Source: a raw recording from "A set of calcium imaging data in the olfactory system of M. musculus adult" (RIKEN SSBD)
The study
Two-photon GCaMP imaging in living adult mice of olfactory sensory neurons and of mitral/tufted cell dendrites in olfactory bulb glomeruli. The collection varies airflow rate, odor, dilution, and periodic versus continuous airflow; each movie is one trial.

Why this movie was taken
It is one guaiacol trial (1:1000) under periodic nasal airflow, one artificial sniff per 0.6 s. Odor, dilution, sniff period and cell type (mitral/tufted dendrites) are inferred; the GCaMP variant is not recorded. Both panels show the same 509 x 24 µm strip, 0.66 µm per pixel. Top: fluorescence (gray, fixed contrast, gamma 0.8, lightly smoothed). Bottom: dF/F against the 47-52 s mean (4 µm blur): black no change, red +30%, yellow +80%, white +150% or more, blue -25%, cyan -50%. There are 207 frames, 0.106 s apart, each the mean of 3 scans, covering 47.0-68.8 s of a 76 s recording. Stimulus times are not recorded; odor onset at about 54 s is inferred from other sampled trials. There is no motion or bleaching correction, detector offset is not subtracted, and strong signals can clip. Glomerular borders are not labelled.

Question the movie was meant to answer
Does fluorescence along this strip change around odor presentation, where and when, and does it vary with the sniff cycle?

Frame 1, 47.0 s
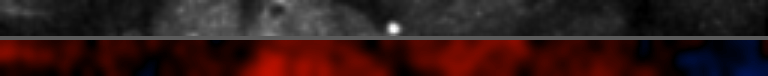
Mitral and tufted cells (inferred to be the labelled type) are being filmed in the glomerular layer of the olfactory bulb, where their apical dendrites branch into tufts. In each glomerulus these tufts receive glutamate from sensory axons that share one odorant receptor, while periglomerular and short-axon cells shape the input. GCaMP brightens as spikes and synaptic drive raise dendritic calcium. In other work, air movement alone entrains this circuit, at least partly because sensory neurons are mechanosensitive [PMC7378796]. The trial asks which glomeruli guaiacol adds to or suppresses from that background, and whether the 0.6 s sniff rhythm shows in their calcium.

The dendrites are now in the pre-odor state, and they are not silent. Two neighbouring territories, each about 80-90 µm wide and so glomerulus-sized, sit roughly 15% above their own 47-52 s mean, a little more in their brightest parts, while one end of the strip lies slightly below. This probably reflects airflow-driven or spontaneous activity, but one frame cannot separate a sniff peak from slow drift. The brighter neuropil encloses a dark, roughly 10 µm gap, perhaps a capillary or unlabelled cell. A compact bright body of similar size shows almost no relative change; it could be a heavily labelled soma or an autofluorescent cell, and its brightness alone does not indicate activity.

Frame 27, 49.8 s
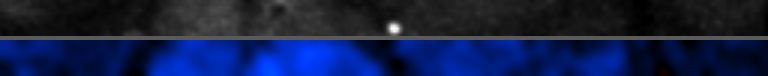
Before odor, the tufts' calcium rises and falls about once per artificial sniff. The two central glomeruli peak near 47.1, 47.7, 48.2, 48.8 and 49.5 s, with lows between them and again at 49.8 s. This settles the question left open earlier: the change is a fast rhythm, not slow drift, and its period of about 0.6 s makes airflow the probable driver. A typical swing runs from about 20% below the mean to 15-30% above it. The lows are probably troughs between bursts of excitation, not inhibition.

The glomeruli are nearly, but not exactly, in step. The strip end beyond the gap-containing territory runs slightly late: its largest rise peaks at 48.4 s, about 0.1 s after the roughly 60 µm territory between them. The far portion of the tissue past the bright body runs early: at 49.3 s it is already about 10% up, while the central glomeruli are only reaching baseline. The roughly 60 µm territory also varies most in strength, reaching about +30% at 48.3 and 48.8 s but only +5% at 49.5 s. Receptor-specific input timing, local inhibition or a mitral/tufted mix could set these differences. Territory borders stay put, arguing against lateral motion as the cause.

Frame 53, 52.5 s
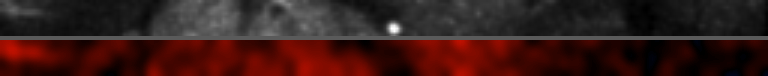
The tufts are still in the pre-odor rhythm, probably excited by each artificial sniff. After the trough at 49.8 s, the gap-containing glomerulus peaks near 50.0, 50.7, 51.3, 51.9 and 52.5 s and falls to about -20% between peaks, so every sniff evidently reaches this part of the bulb.

The roughly 60 µm neighbour does not answer them all. It reaches about +30% at 50.7 s, then nearly misses the next sniff: at 51.2-51.3 s it only climbs back to about 5% below its mean, while the gap-containing glomerulus makes its largest rise so far, above +25%. Two later sniffs bring it back to about +10-15%. Because only one of two adjacent glomeruli fails, a weak airflow pulse is an unlikely cause; local inhibition, or fluctuating transmission or excitability, is more plausible.

Timing differences are smaller than these differences in strength. The far portion of the tissue past the bright body leads by about 0.05 s on average, and the strip end beyond the narrow neighbour lags slightly. The two central glomeruli peak almost together through these cycles.

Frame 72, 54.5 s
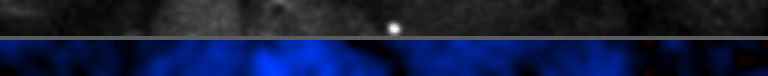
The tufts are still driven once per artificial sniff. Calcium peaks at 52.5, 53.1, about 53.7 and about 54.3 s, and between peaks falls to about 20% below the mean in the central glomeruli, as a 0.6 s drive predicts. Dendrites therefore clear much of each transient within about 0.3 s.

A small phase difference now separates the central pair. On the last three sniffs the gap-containing glomerulus rises first: at 53.6 and 54.2 s it is already near +15-20% while its roughly 60 µm neighbour is near baseline, and it peaks about 0.05-0.08 s sooner. Four preceding cycles showed almost no such gap, so this lead is not fixed. Past the bright body, the far portion rises earlier than the tufts next to the body and is already falling at 52.5 s, so that territory is probably two units.

The gap-containing glomerulus reaches about +20% at 54.2 s, near the inferred odor onset, but this is an ordinary peak, and it is in trough again by 54.5 s. No guaiacol response is yet visible.

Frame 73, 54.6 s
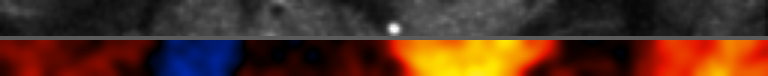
Guaiacol has probably begun to drive selected glomeruli. Within one 0.1 s step, the mitral/tufted tufts just past the bright body go from about 12% below their mean to roughly +70%, about twice the largest sniff peaks so far. The territory at that far end of the strip, which barely followed the airflow before, reaches about +45%, while tufts between the two stay near baseline. The jump suggests a synchronous burst of sensory input with strong postsynaptic firing. The bright body and borders hold still, so lateral motion is unlikely.

The other glomeruli look like an ordinary sniff cycle. The gap-containing glomerulus recovers from nearly 20% below its mean to baseline, whereas its roughly 60 µm neighbour remains 10-15% low. One sniff earlier, at the matching moment (54.0 s), that neighbour was even lower, so it is probably still in its trough rather than inhibited by odor.

A sharp onset near the inferred odor time favours an odor response; repetition on later sniffs would strengthen this.

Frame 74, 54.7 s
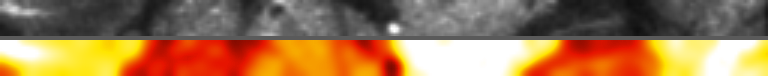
Guaiacol is now probably driving dendrites along most of the strip, with very different strength from glomerulus to glomerulus. Within about 0.1 s the tufts just past the bright body climb from roughly +70% to at least +150%, the top of the scale, and those at that far end reach about +100% to +150%. Both led at 54.6 s, and their continued rise fits strong receptor input amplified by mitral/tufted firing.

The opposite strip end joins a step later, jumping from about +15% to +90% or more, with a thin elongated process, possibly a dendrite, brightening most. Longer input latency or local circuit delay could explain this. The gap-containing glomerulus reaches nearly +60%, about twice its largest pre-odor peak.

Its roughly 60 µm neighbour swings from about -12% to +30%. That height alone matches its stronger sniff peaks, but it has come early: at the matching moment one sniff before (54.1 s) this glomerulus was still below its mean. Odor has therefore probably begun to excite it too, and the low at 54.6 s was a trough rather than odor-evoked inhibition. The dim tissue between the strongest territories rises to about +40%, four times its usual peak, perhaps partly through out-of-focus light.

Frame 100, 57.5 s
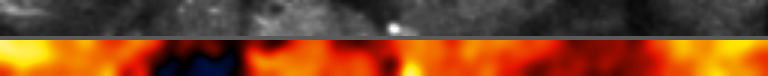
Guaiacol is probably still driving the tufts, and their response is patterned by the artificial sniff. Five bursts follow one another, near 54.8, 55.4, 56.0, 56.6 and 57.2 s. The tufts just past the bright body and both strip ends exceed +130% on each and fall to about +40-80% between them, so the lower level at 57.5 s is a trough, not the end of the response. Pre-odor troughs lay below baseline; residual calcium or continuing input probably raises the floor.

The weaker glomeruli follow different courses. The narrow neighbour responds strongly at first, reaching about +75% near 54.9 s, more than twice its largest pre-odor peak, then +50% near 55.5 s and only +20-30% by the next sniffs. Its strong neighbours fade far less, so their stray light cannot explain this early surge. Rapid receptor adaptation, transmitter depletion or lateral inhibition recruited by odor could cut it back. The far portion past the bright body also declines, from about +90% to +55%.

The gap-containing glomerulus does the opposite between sniffs. Its peaks hold near +60-70%, but its trough climbs from near baseline at 55.2 s to about +35%, as if excitation or calcium outlasts each sniff. In other work, glutamate drive to these dendrites likewise adapts in some glomeruli and builds in others over successive inhalations [PMC8059884].

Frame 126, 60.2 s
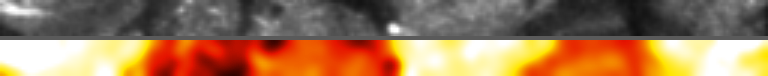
Guaiacol is probably still driving the same glomeruli about six seconds after onset, in sniff-locked bursts that fade only slightly. Five more bursts, near 57.8, 58.4, 59.0, 59.6 and 60.2 s, lift the tufts just past the bright body and both strip ends to about +140-155%, against +170-200% on the first two odor sniffs, with troughs near +35-60%. Modest receptor adaptation could account for the loss of about a fifth. The thin process still leads in size but also drops to about +90% between bursts, so its calcium clears too. The gap-containing glomerulus weakens more clearly, its peaks falling from nearly +60% to about +45%, while its floor stays raised.

The narrow neighbour continues at +20-30%, not much above its pre-odor peaks, and near its usual place in the cycle. It looks late at 58.9 s, when it is at baseline and the strong glomeruli are already near their peak, mainly because the strong glomeruli now peak about 0.1 s earlier in the sniff than they did before odor. Stronger sensory drive reaching threshold sooner would do this; in other work mitral cells in particular signal excitation by advancing their phase [PMC7378796]. The neighbour's timing therefore does not require inhibition.

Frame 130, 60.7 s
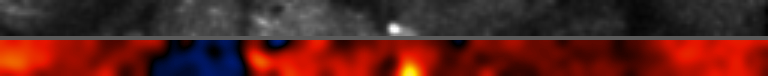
Guaiacol drive to the strongly responding tufts has probably ended or missed a sniff. From 60.2 s their calcium falls as after earlier bursts, halving in roughly 0.2 s: by 60.6 s tufts just past the bright body have dropped from about +130% to +20%, and both strip ends to roughly +40%. The difference is that no new burst begins. At the same phase (54.7, 57.1 and 58.9 s) these tufts were already high, whereas at 60.7 s they are only about +10-30%, below every earlier odor-period trough. Loss of odor input is the simplest explanation; a weak or delayed sniff remains possible until the next cycles.

The narrow neighbour falls from about +25% to nearly -15%, then recovers slightly, consistent with its usual trough. The gap-containing glomerulus stays near +25%, so its raised floor largely persists, perhaps through slower input or local excitation. A small spot beside the bright body stays near +70%, possibly a slowly clearing process, though slight focus shift could mimic this.

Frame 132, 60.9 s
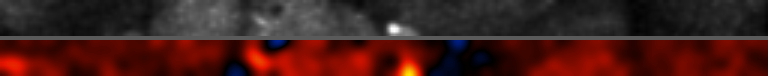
Guaiacol's drive has probably ended while the sniff rhythm continues. The narrow neighbour's tufts rise from about -7% to +10% within 0.1 s and hold there, so a sniff-timed burst of input evidently still reached the bulb. The far portion past the bright body also makes a small rise, to about +15%. At the matching phase five cycles earlier (57.9 s), the narrow neighbour was also raised, but the strong responders stood above +110%. Now they only decline: both strip ends ease to about +10%, and tufts just past the bright body reach baseline. This weakens the missed-sniff explanation left open at 60.7 s.

The strong tufts show no clear airflow peak either. Residual calcium decay could mask a small one; receptor adaptation or lingering inhibition could also suppress it. The gap-containing glomerulus, which used to peak with each sniff, shows no rise as its neighbour does and drifts from about +23% to +17%. The spot beside the bright body is still above +50%, so calcium recovery is uneven.

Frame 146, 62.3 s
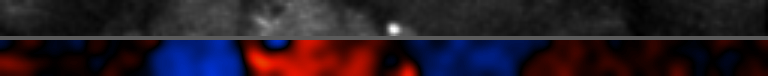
The airflow rhythm returns unevenly after odor, and the gap-containing glomerulus has lost almost all of it. That glomerulus holds about +15-25% with only a few percent of ripple, although before odor it swung about 20% either way on each sniff. Tonic excitation or slowly clearing calcium could hold the level up, but clipping of a rhythm from below does not follow from a raised floor; its sniff-timed input has probably weakened through adaptation, depletion or inhibition.

Its narrow neighbour still follows each sniff, peaking at about +10-15% near 60.9, 61.5 and 62.1 s and falling to about -15 to -20% between, so the airflow itself has not stopped. The strong responders show no odor-sized burst over these cycles, so guaiacol's drive has almost certainly ended.

Just past the bright body, tufts sit mostly 5-10% below baseline, reaching baseline only near 62.1 s; adaptation, lingering local inhibition or slight focus drift could cause this. The far portion of that territory instead stays about 10% above baseline, again behaving as a separate unit. The spot beside the bright body declines from above +50% to about +20%, supporting slow calcium clearance.

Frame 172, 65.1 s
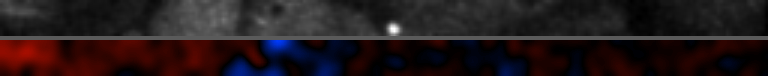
Airflow still drives most tufts once per sniff, while the after-effect of guaiacol in the gap-containing glomerulus fades smoothly. Its calcium slides from nearly +20% at 62.3 s to about +5% at 64.1 s and just below baseline at 65.1 s, with almost no sniff peak on the way. A decline through every phase points to persistent excitation wearing off, or slow calcium clearance, rather than a shift in timing. In other glomeruli, glutamate drive can also outlast odor and return slowly [PMC8059884]. A bright process at its rim fades over the same seconds, and the territory does not shift sideways, so slow clearance explains the rim better than tissue movement.

The narrow neighbour keeps its rhythm, from about -20% to +10-15% on most sniffs, with weaker ones such as 63.9 s. The strip end beside it makes peaks of about +10%, as large as before odor.

Past the bright body, the tufts swing only between about -12% and +5%, roughly a third of their pre-odor modulation, so adaptation or lingering inhibition remains possible. The far portion stays slightly raised. The spot beside the bright body has returned near baseline.

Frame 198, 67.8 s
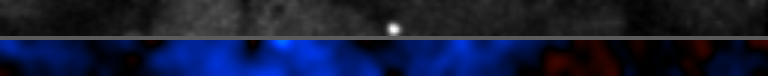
The narrow neighbour and the tufts past the bright body still follow the artificial sniff, but the gap-containing glomerulus has moved from lingering excitation to a calcium level near its old troughs. Three sniffs apart, at 65.1 and 66.9 s, the narrow neighbour is similarly raised, while the gap-containing glomerulus drops from about baseline to nearly -20%. It is still about -19% at 67.4 s, near the phase of its pre-odor peak, and it stays low through every other phase. It has therefore lost nearly all of its airflow peak. Sensory adaptation, transmitter depletion or local inhibition could cause this. Because its neighbour reaches about +20% at 66.8 s and +10% at 67.4 s, a bulb-wide loss of input is unlikely; its internal texture is also nearly unchanged, which makes a large local focus shift less likely.

Just past the bright body, the sniff rhythm is partly recovering: each swing is larger than in the first seconds after odor, though peaks reach only about +4% and the average stays about 6% low. At 67.8 s both these tufts and the narrow neighbour are in trough, whereas the territory's far portion is already rising, supporting two separately timed units.

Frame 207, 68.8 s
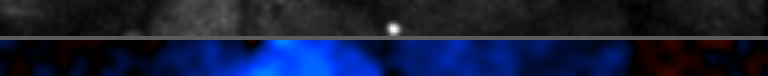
At the end of the movie, airflow still drives most tufts once per sniff, but the bulb has not returned to its pre-odor state about 8 s after guaiacol's drive ended. The narrow neighbour shows whole cycles: its calcium is about 20% low at 67.8 and 68.4 s and peaks near +10% at about 68.0 and 68.6 s, rising and clearing within roughly 0.2-0.3 s each.

The gap-containing glomerulus sinks to about -25%, only slightly below its pre-odor troughs, so it looks like a glomerulus without its sniff peaks rather than one pushed far under its resting level. It keeps a ripple of about 5-8%, least low at 67.8 and 68.4 s, when its neighbour is in trough. That is nearly half a cycle away from its own pre-odor peak, so the ripple may reflect weak sniff-timed inhibition or a displaced input rather than its former excitation. Adaptation, transmitter depletion or local inhibition could have removed the main peak; the sharp border with a cycling neighbour argues against bulb-wide input loss, and its unchanged texture against a large focus shift.

Past the bright body, the tufts again peak near baseline, so their recovery remains incomplete. The far portion is raised earlier in the cycle, again suggesting two units.

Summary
Mitral/tufted dendrites (inferred cell type) collect receptor-specific sensory input in each glomerulus, and local circuits shape it. Before odor (47.0-54.5 s), calcium in the responsive glomeruli cycled from about -20% to +15-30%, consistent with airflow exciting sensory neurons at each 0.6 s artificial sniff; peaks differed by up to about 0.1 s between territories, and one glomerulus nearly missed a sniff at 51.2 s.

At 54.6 s, tufts just past the bright body jumped to about +70%. By 54.7 s both strip ends had joined, and the strongest tufts reached +150% or more. These glomeruli fired in ten sniff-paced bursts, with raised troughs, until about 60.2 s, fading by about a fifth. The gap-containing glomerulus rose to about +60-70% with a climbing floor. Its narrow neighbour surged to about +75% and +50% on the first two odor sniffs, then fell back to +20-30%.

After 60.2 s the strong signals fell by half or more within about 0.3 s, and no odor-sized burst followed. Recovery then diverged: the narrow neighbour kept cycling, tufts past the bright body stayed slightly low with weak sniff peaks, and the gap-containing glomerulus, already almost without a sniff rhythm at 61 s, slid from about +20% to -25% by 68.8 s.

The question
The movie answers partly. Fluorescence clearly changes in particular glomeruli: large increases run from 54.6 to about 60.2 s past the bright body and at both strip ends, with weaker or briefer responses between. Onset near the inferred odor time makes guaiacol the probable cause, but unrecorded stimulus times and a single trial leave that unproven.

Sniff dependence is well supported. Signals repeat every 0.60 s before (47.0-54.5 s) and during odor (54.7-60.2 s), and in most territories after it, except the gap-containing glomerulus and the strip end past the bright body, which hardly followed airflow even before odor. Without an airflow trace, absolute phase is unknown. The colour scale tops out at +150%, but the fluorescence itself shows the slight fading. Nothing shifts sideways measurably; uncorrected axial drift still limits the late baselines.

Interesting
1. The gap-containing glomerulus stays excited after odor yet loses its airflow rhythm at once; its final level is only slightly below pre-odor troughs. Receptor adaptation, transmitter depletion or inhibition could do this. In other work, suppressed dendritic calcium nearly always came with reduced glutamate input [PMC8059884], which favours lost input. Confidence: high for the lost rhythm, low for the cause. Repeat with blank trials and a structural marker, image sensory terminals, and block GABA receptors locally.

2. Guaiacol moves the strong glomeruli about 0.1 s earlier in the sniff, while the narrow neighbour and gap-containing glomerulus keep their timing. Stronger receptor drive could reach threshold sooner, or mitral cells could advance their phase. Confidence: fairly high for the shift, low for the mechanism. Record airflow and image faster, in terminals and in identified mitral and tufted dendrites.

3. The narrow neighbour answers the first two odor sniffs strongly, then nearly returns to its airflow-sized peaks while others keep firing. Its receptors may adapt quickly, or inhibition recruited by the strong glomeruli may cut it back. Confidence: high for the decline, low for the cause. Vary concentration, and silence short-axon or periglomerular cells while imaging its sensory input.

